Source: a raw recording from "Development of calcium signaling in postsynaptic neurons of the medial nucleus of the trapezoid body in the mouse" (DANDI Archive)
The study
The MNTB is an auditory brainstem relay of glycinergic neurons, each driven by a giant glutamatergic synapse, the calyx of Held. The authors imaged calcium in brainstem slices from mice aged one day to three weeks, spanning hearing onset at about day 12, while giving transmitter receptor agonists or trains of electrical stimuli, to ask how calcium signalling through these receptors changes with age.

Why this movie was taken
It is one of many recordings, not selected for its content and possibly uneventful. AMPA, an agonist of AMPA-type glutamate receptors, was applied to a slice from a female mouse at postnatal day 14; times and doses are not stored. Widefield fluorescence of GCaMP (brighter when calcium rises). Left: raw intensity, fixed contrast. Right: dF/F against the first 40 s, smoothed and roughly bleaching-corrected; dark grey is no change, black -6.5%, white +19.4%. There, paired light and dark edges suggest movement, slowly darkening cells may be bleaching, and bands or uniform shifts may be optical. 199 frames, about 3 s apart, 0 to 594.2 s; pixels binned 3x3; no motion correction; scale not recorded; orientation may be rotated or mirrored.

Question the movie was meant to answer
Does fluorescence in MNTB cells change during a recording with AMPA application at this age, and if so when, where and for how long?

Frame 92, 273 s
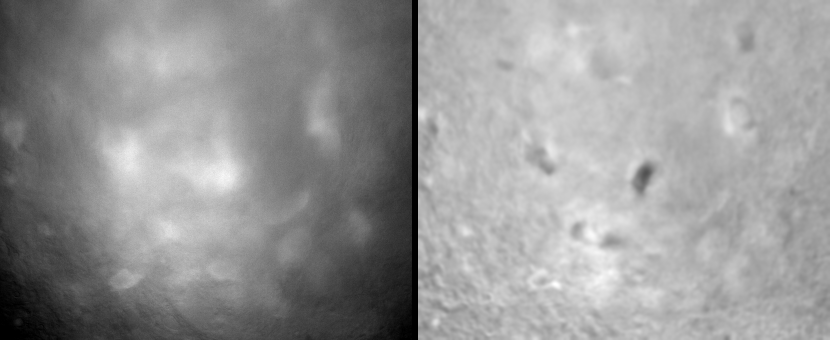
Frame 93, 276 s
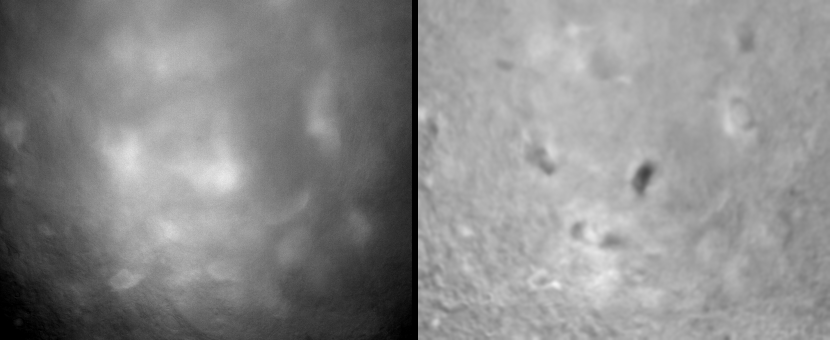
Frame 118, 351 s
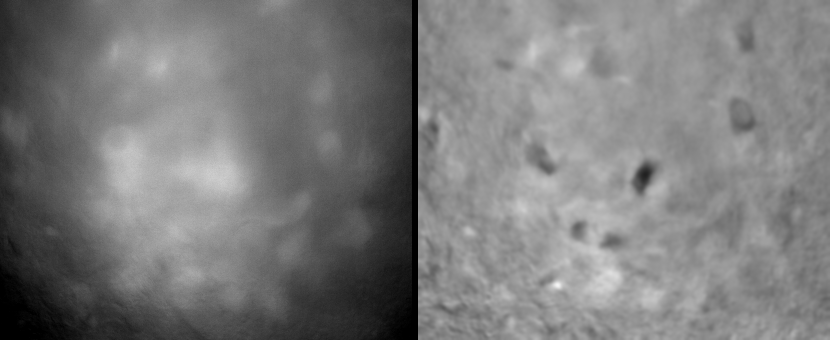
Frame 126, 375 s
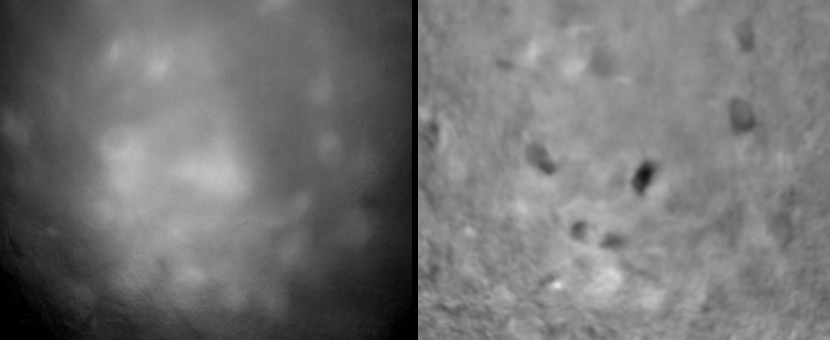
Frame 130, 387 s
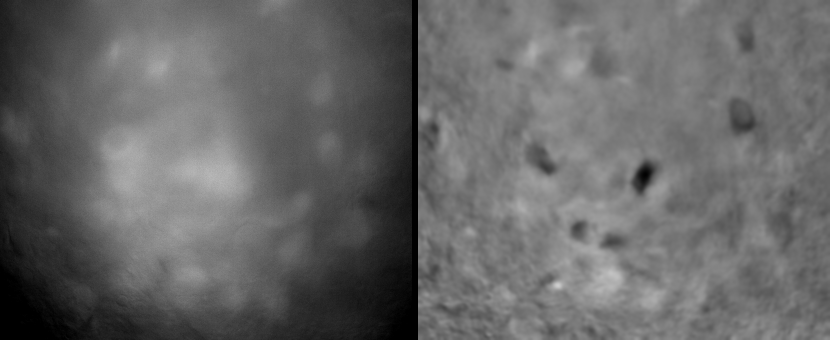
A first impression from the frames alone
A neuron that responded to the stimulus loses its fluorescence within about 24 s and never recovers it. Seen: this cell breaks away from the tissue rise by 180-186 s and keeps a raised rim until about 321 s. It is then much dimmer by 339 s and a dark silhouette from 351 s to the end, while blurred cells on either side persist in the raw image. The earlier measurement puts its late contrast below its resting contrast, so return to resting calcium is not enough. Established: sustained glutamate receptor activation can load neurons with calcium and rupture their membrane, releasing cytosolic protein. Inference: loss of GCaMP from a dying cell, more than two minutes after its response peaked. Caveats: the sharp dark silhouette is partly the imprint of the sharp baseline image, and the whole raw image blurs in the same period. Acidification quenching GCaMP or a local depth shift could also contribute.

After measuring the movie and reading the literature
One neuron suddenly loses its glow after AMPA
In a brain slice given the glutamate-receptor drug AMPA, one strongly responding neuron suddenly lost most of its fluorescence within about a minute while the tissue touching it briefly brightened, which fits a leaking cell, although no membrane test was made and slow blurring of the movie hides how complete the loss was.

What decides the mechanism could not be tested: there is no membrane dye, calcium-insensitive channel, z-stack or agonist-free recording.

What is seen concerns one neuron, lying between two blurred neighbours. Its contrast doubles by 192 s and declines slowly until frame 110 (327 s). There the decline breaks: the slope steepens about eleven-fold and the cell fades with a time constant near 18 s. Three quarters of the fall takes 24 s, most of the rest another 20-35 s. Both neighbours end close to their starting contrast and stay visible on either side of the gap.

The movie blurs throughout, but gradually. Sharpness in five other regions shows no step at 327-351 s and no tile moves by more than 0.3 pixel, so blur does not make the sudden break. Blur does, however, undermine the first reader's argument that the cell ends below its resting contrast. At 405 s it keeps 38% of its initial contrast; six ROIs away from the cluster keep 22-60%, mostly after gradual fading. A sudden return of calcium to rest in an already blurred cell could end at the same level.

The rim argues against that. In the frame when the loss begins, the touching lower neighbour brightens by about 100 raw units while ROIs elsewhere fall, and a weak rim, 2-5 pre-event SD, follows for a few frames. This is in undetrended single-frame data, so it is not made by averaging or projection. It may be escaped GCaMP, bright in millimolar calcium, or the neighbour's calcium response to a failing cell. These cannot be separated here.

Sudden losses number four in two animals: three in this movie and one faint cell in another P14 AMPA movie. They occur in 1 of 4 testable other movies, and not in the other P14 AMPA, the P14 NMDA or the usable P7 AMPA movie. The rim is seen in 1 of 4. Two of the three cells in this movie are weak cases: one had been brightening beforehand, the other had already faded. No drug or age specificity follows.

I put leakage of indicator from this one cell at about 65%, sudden calcium clearance plus blur at about 18%, and AMPA overload as the cause at about 45%. The paper, in the parts read, describes sustained AMPA responses averaged over 8-12 cells and no cell loss. The nearest paper opened, PMC11232372, shows calcium-loaded GCaMP-filled neurons and propidium-positive cells in slices. What is left as new is the timing of one sudden loss in an MNTB cell, with brightening beside it. It is a caution for decay and area measurements, and tdTomato, which these mice co-express, could test it.

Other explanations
1. A rapid return of calcium to rest seen in an already blurred cell (about 18%): the final level is compatible with this, because similar fractions remain in other blurred cells. It does not predict the rim, and no other cell clears as suddenly at that time.
2. Focus or depth change alone (about 7%): real throughout, but gradual; no step at 327-351 s, and a lateral blur that matches the upper neighbour (921 vs 919) predicts 1009 in the lost cell against 260 observed. Against this test: the neighbours may lie deeper, so one blur need not apply to all.
3. Acid quenching of GCaMP (about 5%): possible, but predicts no rim.
4. Detachment or displacement (about 5%): the cell fades in place and no bright body is seen leaving.
For the rim only: a calcium response of the touching neighbour to potassium or glutamate from a failing cell, instead of escaped GCaMP. Not separable here.

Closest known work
Nearest opened: PMC11232372 (passages): acute neonatal mouse cortical slices, GCaMP6s with propidium iodide; calcium-loaded GCaMP-filled neurons and dead cells are abundant near the surface. Same: calcium-loaded neurons and membrane failure in slices. Differs: cortex, slicing trauma, a real membrane dye; the passages read show no timed loss from a single cell. Left as new: the timed, sudden loss in one MNTB cell during AMPA with brightening beside it, without a membrane dye.
Also: PMC9313431 (abstract only), glutamate and delayed calcium deregulation in culture; PMC8416103 (opened by keywords), review of calcium-permeable AMPA receptor excitotoxicity; PMC7643106 (opened by passages), swelling and death in submerged slices by patch clamp; PMC6100089 (abstract only), GFP fluorescence as a viability measure in a carcinoma line.

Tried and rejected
- Defocus of a pre-event image, lateral shift: do not explain the knee.
- Illumination flicker: common to all ROIs, removed by ring subtraction.
- Display clipping: at most 0.1% bright-clipped pixels in the five frames checked.
- dF/F panel: its sharp dark silhouette is partly the imprint of the sharp baseline, so it was not used as evidence.
- Averaging or detrending: linear extrapolation against a slowing global decline makes late rims in a check too bright; only the early far-ring-subtracted values are used. The one-frame rise of the lower neighbour is in undetrended, single-frame data.
- 'Below resting contrast' as proof of indicator loss: dropped, since other ROIs end similarly low.
- Rim at (194,281): confounded by row gradients; at (164,230): none. Losses at about 378 s in rec_16244170 occur in several cells at once, probably movement.

